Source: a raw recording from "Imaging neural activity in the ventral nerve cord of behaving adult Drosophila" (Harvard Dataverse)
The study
The authors open the dorsal thorax of adult flies for two-photon imaging of nerve cord neurons and neck-connective axons during limb movement. Earlier work had shown that artificially activating MDNs makes flies walk backwards; their natural activity was unknown.

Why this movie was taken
It is one of many trials collected to assess MDN function, not chosen for its content; there is no control group. A tethered adult female (MDN > GCaMP6s, tdTomato) stands on an air-supported ball. Left: x-z cross-section of the neck connective; cyan is GCaMP6s (calcium), red is tdTomato (activity-independent), white is both. Spots are not individually identified and may include other axons; the fly's left/right is unrecorded. Shared shifts or brightness changes suggest tissue motion, which is uncorrected. Horizontal scale 0.145 µm/px; depth scale unknown. Right: infrared side view; yellow is a computed tint for moving pixels; black means no video (available 1.0-289.5 s). 300 frames, 0.968 s apart; each left image averages 2 scans, and each right image is one snapshot, so steps and walking direction are unresolved. 23 air puffs: 65.8, 69.5, 75.4, 87.6, 95.0, 100.8, 107.3, 114.4, 119.8, 129.4, 143.5, 151.0, 161.0, 169.8, 178.4, 188.2, 198.7, 209.0, 218.6, 230.0, 240.7, 256.5, 261.1 s.

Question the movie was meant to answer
How, if at all, does calcium in these axons relate to the fly's behaviour?

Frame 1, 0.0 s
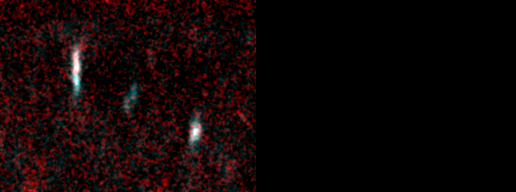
Moonwalker Descending Neurons (MDNs) carry commands from the brain to the leg circuits of the nerve cord, and here their axons are cut in cross-section where they pass through the neck connective. Other work describes two pairs, with cell bodies in the brain and axons that cross the midline and descend to the leg neuropils, where they recruit circuits for backward stepping. Spikes travelling down an axon open voltage-gated calcium channels, and the incoming calcium brightens GCaMP6s. That sensor rises over tenths of a second and decays over a second or so, so it reports bouts of firing rather than single spikes. tdTomato ignores calcium, so activity should raise GCaMP6s alone, while tissue motion should alter both. The puffs, starting at 65.8 s, will test whether a startling stimulus engages these axons, and the time before them shows their spontaneous activity.

For now, two axon profiles on opposite sides of the section carry both labels strongly, and a fainter, GCaMP-dominated one lies between them. They are probably MDN axons, possibly more than one per spot, stretched in depth by the optics. GCaMP6s is visible at rest and differs with expression, so one frame cannot tell whether any axon is firing. With no video yet, the fly's behaviour is unknown.

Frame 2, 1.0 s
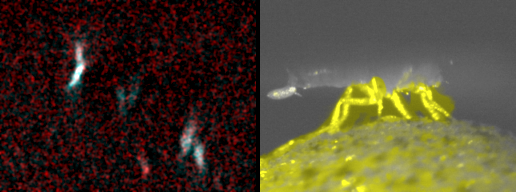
The fly is awake and active well before the first puff, so any axon activity here would accompany self-generated behaviour. It stands with its legs spread on the ball, and the motion tint covers legs, body and ball surface, as expected if its legs are turning the ball by walking or struggling. One snapshot cannot separate these or give a direction.

The axons have probably been moved by this effort rather than excited. The elongated profile on one side now bends, and the one opposite appears as two neighbouring streaks, with tdTomato altered along with GCaMP6s. Leg and neck muscles can shift the connective during a scan, and averaging two displaced scans could double one axon; two adjacent axons are also possible. A tdTomato-dominated spot has appeared between the two sides, perhaps another process carried into the plane. The faint middle profile stays dim. There is no clear GCaMP-only rise, so movement alone does not yet show MDN firing.

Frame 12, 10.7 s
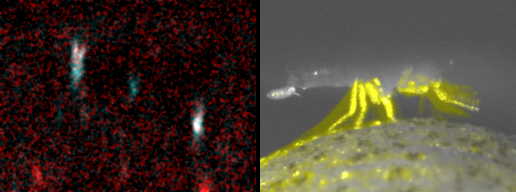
The MDN axons on both sides probably go through a spontaneous calcium bout lasting several seconds while the fly keeps moving its legs. By 2.9 s GCaMP6s outweighs tdTomato in both outer axon profiles, by roughly one and a half to two times, and it stays raised through 8.7 s before dimming to a mixed signal by 10.7 s. Several seconds of elevated signal would fit repeated firing bouts better than one brief burst. tdTomato also varies as the profiles tilt and bend, so moving tissue contributes, but it would not favour GCaMP6s in both axons for so long.

The legs change posture throughout, and one extends clear of the ball at 3.9 and 10.7 s. The ball moves more at some moments than others, and the axons are already bright at 2.9 s, when it moves less, so their signal does not simply follow ball movement. The doubled profile becomes single, splits again, then rejoins, favouring displacement between scans over two fixed axons. The middle profile stays faint.

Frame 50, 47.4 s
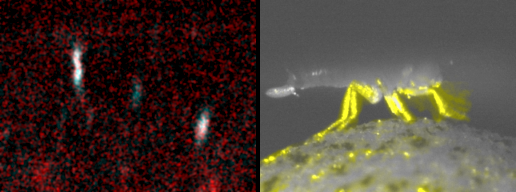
The MDN axons on both sides probably fired a spontaneous bout from about 20.3 s, more than 45 s before the first puff. Both outer profiles had become tdTomato-weighted by 13-19 s, then turned strongly GCaMP6s-dominated together, as they had at 2.9-8.7 s, while the middle profile barely changed. Tissue motion should scale both labels, so this shift is evidence for calcium entry. Similar timing on the two sides suggests shared brain input, although images a second apart cannot resolve which side leads. The signal stays high to about 26 s and has largely fallen back by 29.0 s, so the bout or its aftermath lasts 8 or 9 s.

Vigorous leg movement does not by itself recruit these axons. The legs and ball move strongly at 23.2 s, but also at 34.9 s, when both outer profiles are dim and tdTomato-weighted. A smaller rise appears on both sides at 42.6 s and fades within about two seconds, and by 47.4 s both axons are rising again as the ball moves less. Perhaps a particular action, such as backward stepping, accompanies these bouts, but single snapshots cannot show it.

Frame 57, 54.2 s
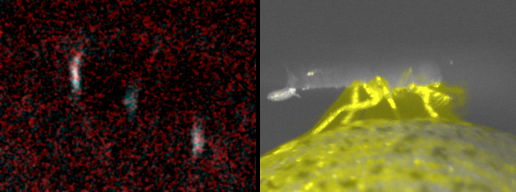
The MDN axons on both sides probably fired another spontaneous bout, this time around a pause in walking. Their calcium was already recovering at 47.4 s; GCaMP6s outweighs tdTomato in both outer profiles at 48.4 s and is strongest at 49.4-50.3 s. The ball slows over the same seconds, is nearly still at 49.4 s and is moving strongly by 50.3 s, so calcium was up before the restart was seen. This would fit a command for a change of action, perhaps stopping or backing up, but snapshots a second apart cannot show direction or whether the axons led it.

The calcium signal then declines from 52.3 s, and at 53.3-54.2 s both outer axons are dimmer and more tdTomato-weighted while legs and ball move vigorously. That strengthens the case that these axons do not track locomotor effort. At 50.3 s all three profiles split or distort together, implying displacement of the connective; displacement alone would not explain the two-sided shift toward GCaMP6s. The middle profile shows no comparable rise.

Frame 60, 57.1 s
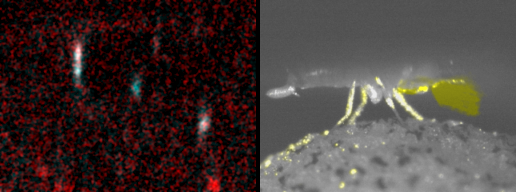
The fly passes from vigorous walking or struggling to standing nearly still, and the MDN axons show no clear calcium bout as it does so. The legs and ball move strongly at 54.2 s; ball movement is declining by 55.2-56.2 s, and at 57.1 s the ball is almost still. Movement is then confined mainly to a limb or other body part at one end of the fly, perhaps an adjustment or grooming. Through this transition both outer axons keep a mixed signal, without the joint GCaMP6s-dominated shift seen at 23.2 and 49.4 s. This weakens the idea that these axons command stopping in general.

The connective also shifts as the fly settles: by 57.1 s all three profiles have moved together in depth, and tdTomato-rich structures appear at the section's edge. The middle profile's clearer GCaMP6s, with its split at 56.2 s, is therefore probably displacement or focus rather than firing.

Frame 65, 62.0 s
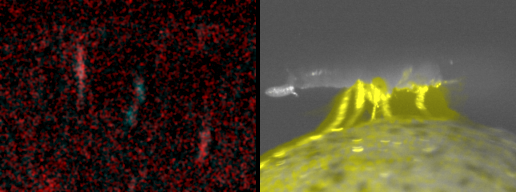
The MDN axons on both sides become quieter while the fly stands, and they stay quiet when it sets off again. GCaMP6s fades relative to tdTomato over 58.1-60.0 s, leaving both outer profiles tdTomato-weighted. A second or two fits calcium being cleared after firing drops. The middle profile keeps its GCaMP6s, so this is not a general loss of green signal. The mixed signal at 57.1 s may therefore have included modest firing as the fly settled, so my earlier doubt about a link to stopping was too firm.

Until 60.0 s the fly holds most legs planted while a limb at one end sweeps, perhaps grooming. Leg movement spreads at 60.0-61.0 s, and by 62.0 s the ball turns fast enough to streak its markings. The outer axons show no calcium rise, so starting vigorous locomotion does not require an MDN bout. Forward walking would fit, but direction is unresolved. The middle profile's bend at 62.0 s is probably displacement.

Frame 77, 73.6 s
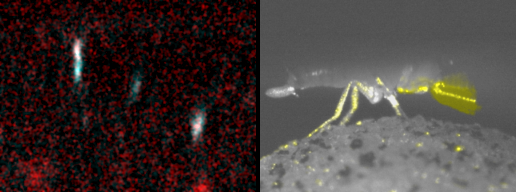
The MDN axons on both sides probably answer the second puff (69.5 s) but not the first (65.8 s). After the first puff both outer profiles stay tdTomato-weighted through 68.7 s while legs and ball move hard; if anything they were still fading from a small, unequal rise at 63.9-64.9 s, which came before any puff. GCaMP6s is back at baseline at 68.7 s, rises on both sides in the image taken at 69.7 s, is strongest at 70.7-71.6 s and is still raised at 73.6 s. With a quiet image just before the puff and a rising one just after, a response to the air is the simplest reading, though one case could be chance.

The ball slows in the same second as the rise and is nearly still only at 73.6 s, with just a limb at one end sweeping, so calcium is up about four seconds before the fly stands. That fits a role in halting or changing action; backing up remains unresolved. Tissue displacement contributes, since tdTomato brightens and an axon splits at 71.6 s, but the middle profile shows no matching rise.

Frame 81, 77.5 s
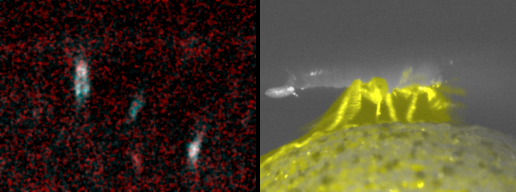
The MDN axons on both sides probably fire a fresh bout as the fly goes from standing to vigorous leg movement, around the third puff (75.4 s). At 74.6 s the ball is still, a limb sweeps, and both outer profiles are back to tdTomato-weighted, so the previous bout had subsided. At 75.5 s GCaMP6s jumps in both while legs and ball move hard. It stays raised at 76.5 s, when the profiles and the tdTomato-rich edge structures lie close to their 74.6 s positions and the middle profile stays faint, so displacement alone is a poor explanation. Each image averages nearly a second, so one labelled 0.1 s after a puff can already contain the response to it.

By 77.5 s calcium is falling although movement remains strong, so effort alone does not sustain it. Puff and movement begin in the same second here, and the single case cannot say which drives the axons. The puff at 65.8 s, delivered during movement, evoked no clear rise, so responses may depend on state. Brief backing away is plausible, but direction is unresolved.

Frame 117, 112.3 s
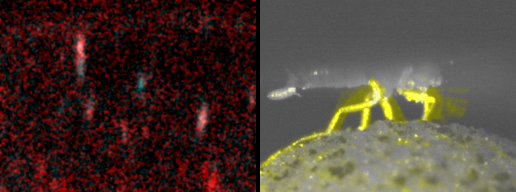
The MDN axons on both sides fire after each of four successive puffs while the fly keeps its legs and the ball moving hard. Both outer profiles fade to their most tdTomato-weighted by 83-87 s, then swing to GCaMP6s-dominated at 88.1 s, just after the puff at 87.6 s. Similar but smaller rises peak at 95.9, 101.7 and 107.5 s, after the puffs at 95.0, 100.8 and 107.3 s, each fading over the next several seconds before the next puff. The images labelled 94.9 and 100.7 s are already mixed; each averages about a second and overlaps its puff, so they probably hold the start of the response. The middle profile does not follow, and tdTomato changes far less than GCaMP6s, so tissue motion is a poor explanation.

Fast ball motion is present both at these peaks and in the quiet intervals, as at 83.3 and 106.5 s, so the calcium follows the stimulus rather than effort. At 112.3 s the ball is nearly still for a moment and the axons are again tdTomato-weighted, so a pause does not by itself recruit them. The connective has shifted in depth there, exposing tdTomato-rich structures, as it did when the fly settled earlier.

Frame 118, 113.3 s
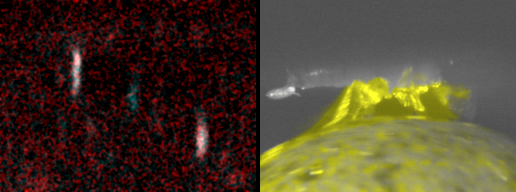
The fly launches from a momentary pause into vigorous leg movement on its own, about a second before the next puff (114.4 s), and the MDN axons show a modest calcium rise as it does so. At 112.3 s the ball is nearly still. By 113.3 s the legs are sweeping fast enough to blur and the ball streaks, so the legs are driving it hard, though its direction is unresolved.

Both outer axons shift from clearly tdTomato-weighted toward a mixed signal, GCaMP6s nearly doubling relative to tdTomato, without the dominance seen near 23.2 and 49.4 s. All three profiles move the same way in depth and the tdTomato-rich structures fade from view, so the connective is probably being displaced by the effort, and that may account for part of the change. Light spontaneous firing is plausible, since this image precedes the puff. Together with the quiet start at 62.0 s, this suggests that movement onset by itself recruits these axons weakly and inconsistently.

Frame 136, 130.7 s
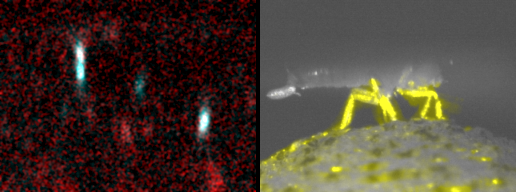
The MDN axons fire after all three puffs here, most strongly after the one at 129.4 s. Both outer profiles, dim and tdTomato-weighted at 128.8 s while legs and ball move fast, are strongly GCaMP6s-dominated at 129.7 s and still so at 130.7 s. The ball is moving at 129.7 s and clearly slower only at 130.7 s, when several legs look planted, so within the one-second sampling calcium rises before the slowing is seen. The tdTomato-rich structures return at 130.7 s, as when the fly settled earlier, so the connective has shifted; but the rise preceded that, and the middle profile changes little.

The 119.8 s puff also gives a clear rise on both sides at 120.1-121.0 s, with the ball slowing briefly, and it fades by about 124 s. After the 114.4 s puff, at 115.2 s, GCaMP6s dominates only in the elongated axon and stays mixed in its partner, on top of the small rise already seen at 113.3 s. The slowing after some puffs fits a command to interrupt walking, perhaps to back up, but the air itself could cause both the slowing and the firing, and direction remains unresolved.

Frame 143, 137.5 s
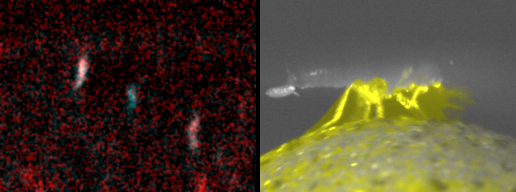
The MDN axons on both sides fall quiet over several seconds, with a small second bout on the way, while the fly returns to vigorous leg movement and no new puff is delivered. GCaMP6s still outweighs tdTomato at 131.7 s and becomes mixed by 132.6-133.6 s. It then rises again on both sides at 134.6-135.6 s with little change in tdTomato, so modest spontaneous firing is likely there. By 137.5 s both outer profiles are dim and tdTomato-weighted. The middle profile keeps its GCaMP6s, so this is not a general loss of green signal. The slow decline fits calcium clearance after the bout, prolonged by continued firing.

The legs are already sweeping widely at 131.7-132.6 s, so the easing near 130.7 s was brief, and the remaining calcium overlaps renewed movement. Backing up then setting off again is possible, but direction is unresolved. By 137.5 s the ball streaks while the axons are quiet, again separating fast locomotion from MDN firing.

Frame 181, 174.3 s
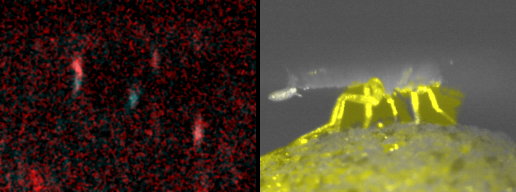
The MDN axons on both sides fire after each of the four puffs in this stretch. Both outer profiles are tdTomato-weighted at 142.3 s, already mixed in the image that overlaps the 143.5 s puff, and mixed to GCaMP6s-rich at 144.3 s. The 151.0 s puff gives the strongest and longest response: GCaMP6s dominates both axons from 151.0 to 153.9 s. The 161.0 s puff gives another clear peak at 161.7 s, and the 169.8 s puff a smaller one at 170.4 s, mixed rather than GCaMP6s-dominated, that is mostly gone two seconds later. Between puffs, as at 159.8 and 168.5 s, both return to tdTomato-weighted. The middle profile does not follow these rises, and although an outer profile splits at 161.7 s, movement alone would not favour GCaMP6s on both sides each time.

The ball keeps moving fast through nearly all of this, at the peaks and in the quiet intervals alike, so the puff is the better predictor and interrupting walking is not required. At 174.3 s, 4.5 s after the last puff, the axons are quiet again. Backing away remains possible but unresolved. Responses vary in size, perhaps with the fly's state or how the air strikes it.

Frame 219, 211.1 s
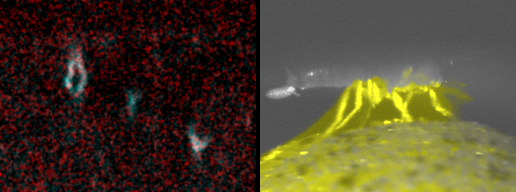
The MDN axons on both sides fire after all four puffs here. GCaMP6s rises to match or outweigh tdTomato in both outer profiles at 179.1-180.1 s, 188.8 s, 199.5 s and 209.1-210.1 s, after the puffs at 178.4, 188.2, 198.7 and 209.0 s, while the middle profile shows no consistent change. By 211.1 s the last response is already waning, and the ring-like profile there is probably one axon bent differently in two averaged scans. The modest mixed signal at 198.5 s, in an image that overlaps its puff, is probably the first part of that response, because both axons were at their baseline a second earlier.

Between puffs both outer axons fall back to tdTomato-weighted, as at 186.9, 192.7, 197.5 and 208.2 s, although the legs keep working and the ball moves fast throughout. Recruitment by the puff, repeated over an almost constant level of movement, is therefore much better supported than coding of effort. Earlier bouts were spontaneous, so the puff is not the only drive. Whether air excites the axons through the antennae and other touch-sensitive organs, or through a change of action such as backing away, remains unresolved.

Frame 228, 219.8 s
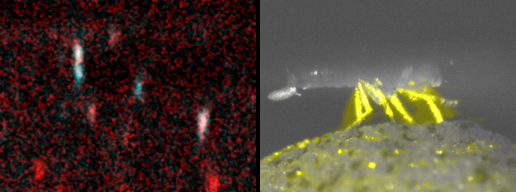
The MDN axons fall quiet during continued leg movement, then fire again around the 218.6 s puff, just before the fly checks its stepping. GCaMP6s fades steadily in both outer profiles from 211 s, and they are strongly tdTomato-weighted by 214-217 s while legs and ball move hard, as expected if the last bout is over and effort does not drive these axons.

Both axons are still at baseline at 217.9 s, and by 218.8 s, in the image that follows the puff, GCaMP6s has risen on both sides, more in the elongated axon. The rise therefore begins at or very near the puff, while the ball is still moving. By 219.8 s the ball has slowed and the legs have just changed posture, and both axons have risen further, the elongated one now with as much GCaMP6s as tdTomato and its partner less. So calcium is up before the slowing is seen. tdTomato brightens at 219.8 s and edge structures return, so steadier, shifted tissue contributes to that image, but not to the first rise. The peak is lower than after several earlier puffs.

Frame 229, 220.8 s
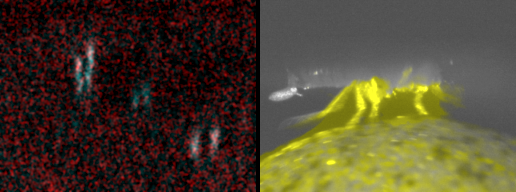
The fly's check is over within about a second: it throws its legs back into vigorous movement, and the ball, slow at 219.8 s, is moving hard by 220.8 s. One leg now reaches out to the side of the ball, so this could be stepping or struggling, and direction is still unresolved.

This effort pulls the neck connective sideways between the two averaged scans. All three profiles double at once, including the middle one, and the tdTomato-rich edge structures disappear. That supports displaced single profiles over pairs of fixed axons. The copies are spaced more widely in one outer axon than in the other two profiles, so the tissue is probably deforming as well as shifting.

The MDN axons show no further calcium rise, but they have not gone quiet either. Splitting spreads and dims both labels together, while the balance of GCaMP6s to tdTomato is almost the same as at 219.8 s on both sides and well above its level before the 218.6 s puff. The calcium from that response therefore persists through the restart, which occurs without a clear new bout.

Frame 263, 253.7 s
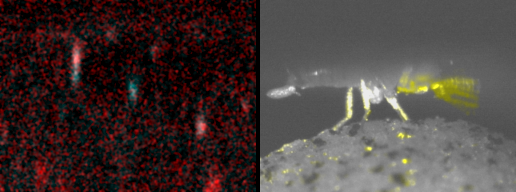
The MDN axons on both sides fire after both puffs here, and the second response begins before the fly slows. Both outer profiles are tdTomato-weighted at 237-240 s while the ball moves hard. At 241.1 s, just after the 240.7 s puff, GCaMP6s has roughly tripled relative to tdTomato on both sides although the ball is still moving fast; the ball slows at 242.1 s and is slower still at 243.0 s, with a limb at one end sweeping. The signal stays mixed until about 246 s, then fades to tdTomato-weighted by 253.7 s, when the fly stands. The 230.0 s puff is followed at 230.4-231.4 s by a smaller rise, about a doubling, during continued fast movement, so response size varies.

At 243.0 and 253.7 s the profiles and edge structures lie in nearly the same places and the fly's posture is similar, yet only at 243.0 s is GCaMP6s raised. Tissue position therefore does not explain it, and standing alone does not produce it; a transient calcium rise does. The order, calcium then slowing, would fit a command to stop or back up, but the air could cause both, and direction is unresolved.

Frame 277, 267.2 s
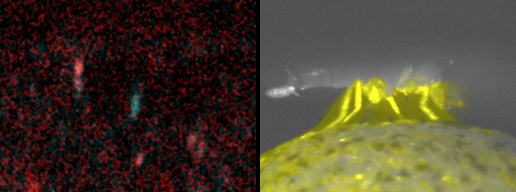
The MDN axons on both sides probably fire another bout from 261.4 s, just after the last puff, while the puff before it produces only a weak response. Both outer profiles are tdTomato-weighted at 255.6 s as the fly stands with a limb sweeping. The 256.5 s puff sets the legs and ball moving at once, yet over 256.6-257.5 s GCaMP6s rises only slightly, about one and a half to two times relative to tdTomato, and both axons stay tdTomato-weighted. Startling the fly into movement therefore does not by itself give a strong bout.

At 260.5 s they are again at baseline. At 261.4 s, after the 261.1 s puff, GCaMP6s rises on both sides, and at 262.4 s both are bright and mixed, while the middle profile stays dim. Better focus may contribute at 262.4 s, since tdTomato also brightens, but the balance between labels had already changed. The legs still work, with the ball at middling speed.

By 264.3 s the signal is falling, and at 267.2 s the axons are tdTomato-weighted with the ball moving. This again fits brief, variable recruitment after puffs rather than coding of effort. Whether the fly backed up is unresolved.

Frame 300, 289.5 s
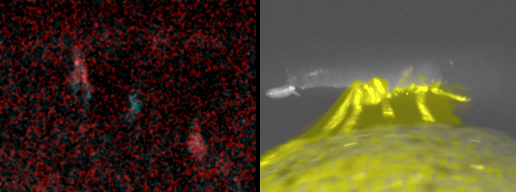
With no further puffs, the MDN axons on both sides stay largely quiet for more than 20 s while the fly keeps moving. Both outer profiles are tdTomato-weighted at 267.2-275.9 and 282.7-289.5 s. At 289.5 s the ball turns fast enough to streak and the elongated profile broadens, probably from displacement. The middle profile keeps its GCaMP6s, so the sensor still gives visible signal and a general loss of green signal does not explain the quiet.

A slight exception comes at 276.9-277.9 s, before the ball slows most and the legs change posture. GCaMP6s rises on both sides, roughly doubling in the elongated axon and less in its partner, then declines through 281.8 s. With no puff for 15 s this is probably light spontaneous firing, much weaker than the bouts in the first minute.

This last stretch fits the trial's pattern: two-sided calcium bouts that usually follow a puff within about a second and fade over several seconds, with occasional spontaneous ones, rather than a signal of locomotor effort. Backward walking remains untested here.

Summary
MDN axons carry brain commands through the neck to leg circuits. Spiking admits calcium and brightens GCaMP6s, while tdTomato helps reveal tissue motion. In this fly, two outer axon profiles, probably MDN, rose and fell together. Before any puff they showed long spontaneous bouts (about 2-10, 20-28 and 47-53 s) and smaller rises at 42.6 and 63.9 s. Once puffs began, activity was largely tied to them: both axons rose after 22 of 23 puffs. After 20 of these GCaMP6s increased at least about 1.8-fold, typically threefold, relative to tdTomato, peaking within about a second and fading over several seconds. The rise at 75.4 s coincided with movement onset, that at 256.5 s was weak, and the first puff (65.8 s) gave none. Of 43 images with GCaMP6s above tdTomato after 65 s, 40 fell within 4 s of a puff. tdTomato rose only about a tenth at puffs, so tissue motion or focus explains little. After the last response the axons stayed largely quiet to 289.5 s despite continued movement.

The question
The movie answers it partly. Calcium in the outer axons follows the air puff far better than leg effort. It was almost unrelated to how much the ball moved (correlation about -0.13), and most puffs evoked it while the ball kept moving fast, with no consistent change in ball movement. The fly slowed within a second or two of some puffs (129.4, 218.6, 240.7 s), and in these calcium was already up in the image before the slowing. That fits a role in interrupting walking or backing up, but the air could cause both. Neither standing (253.7 s) nor fast movement (62.0, 137.5 s) suffices to raise calcium. In other work MDNs receive mechanosensory and looming inputs and are needed for backing away from an obstacle [PMC7710706], so puff responses are plausible. The link is not general: in three trials of another fly from this archive, paired rises occurred without puffs and were larger when the ball was still, and nine puffs evoked no comparable rise. Backward walking, the key prediction, cannot be tested here, and causation is not established.

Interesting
1. The two outer axons are almost locked together (correlation about 0.93), before puffs and after them. A preprint reports that the four MDNs are coupled by Innexin 8 gap junctions between clustered cell bodies, and fire together to start backward walking [PMC13001486]; shared input is the alternative. The pairing is secure, its cause is not. Removing Innexin 8 from MDNs while imaging both axons would separate the two.

2. Puff responses are usually present but vary several-fold, fail at the first puff and are absent in the other fly. Puff direction, walking state or arousal could set the gain; this is a guess. Puffs of fixed direction delivered at random during walking and standing, with ball tracking, would test it, and so would blocking antennal movement.

3. The middle profile kept its GCaMP6s but did not follow the outer axons (correlation near zero) or the puffs. It may be an axon of another cell type, or an MDN with different expression or activity. The difference is fairly secure, its identity unknown. Tracing it to its cell body, or using a more specific driver, would help.

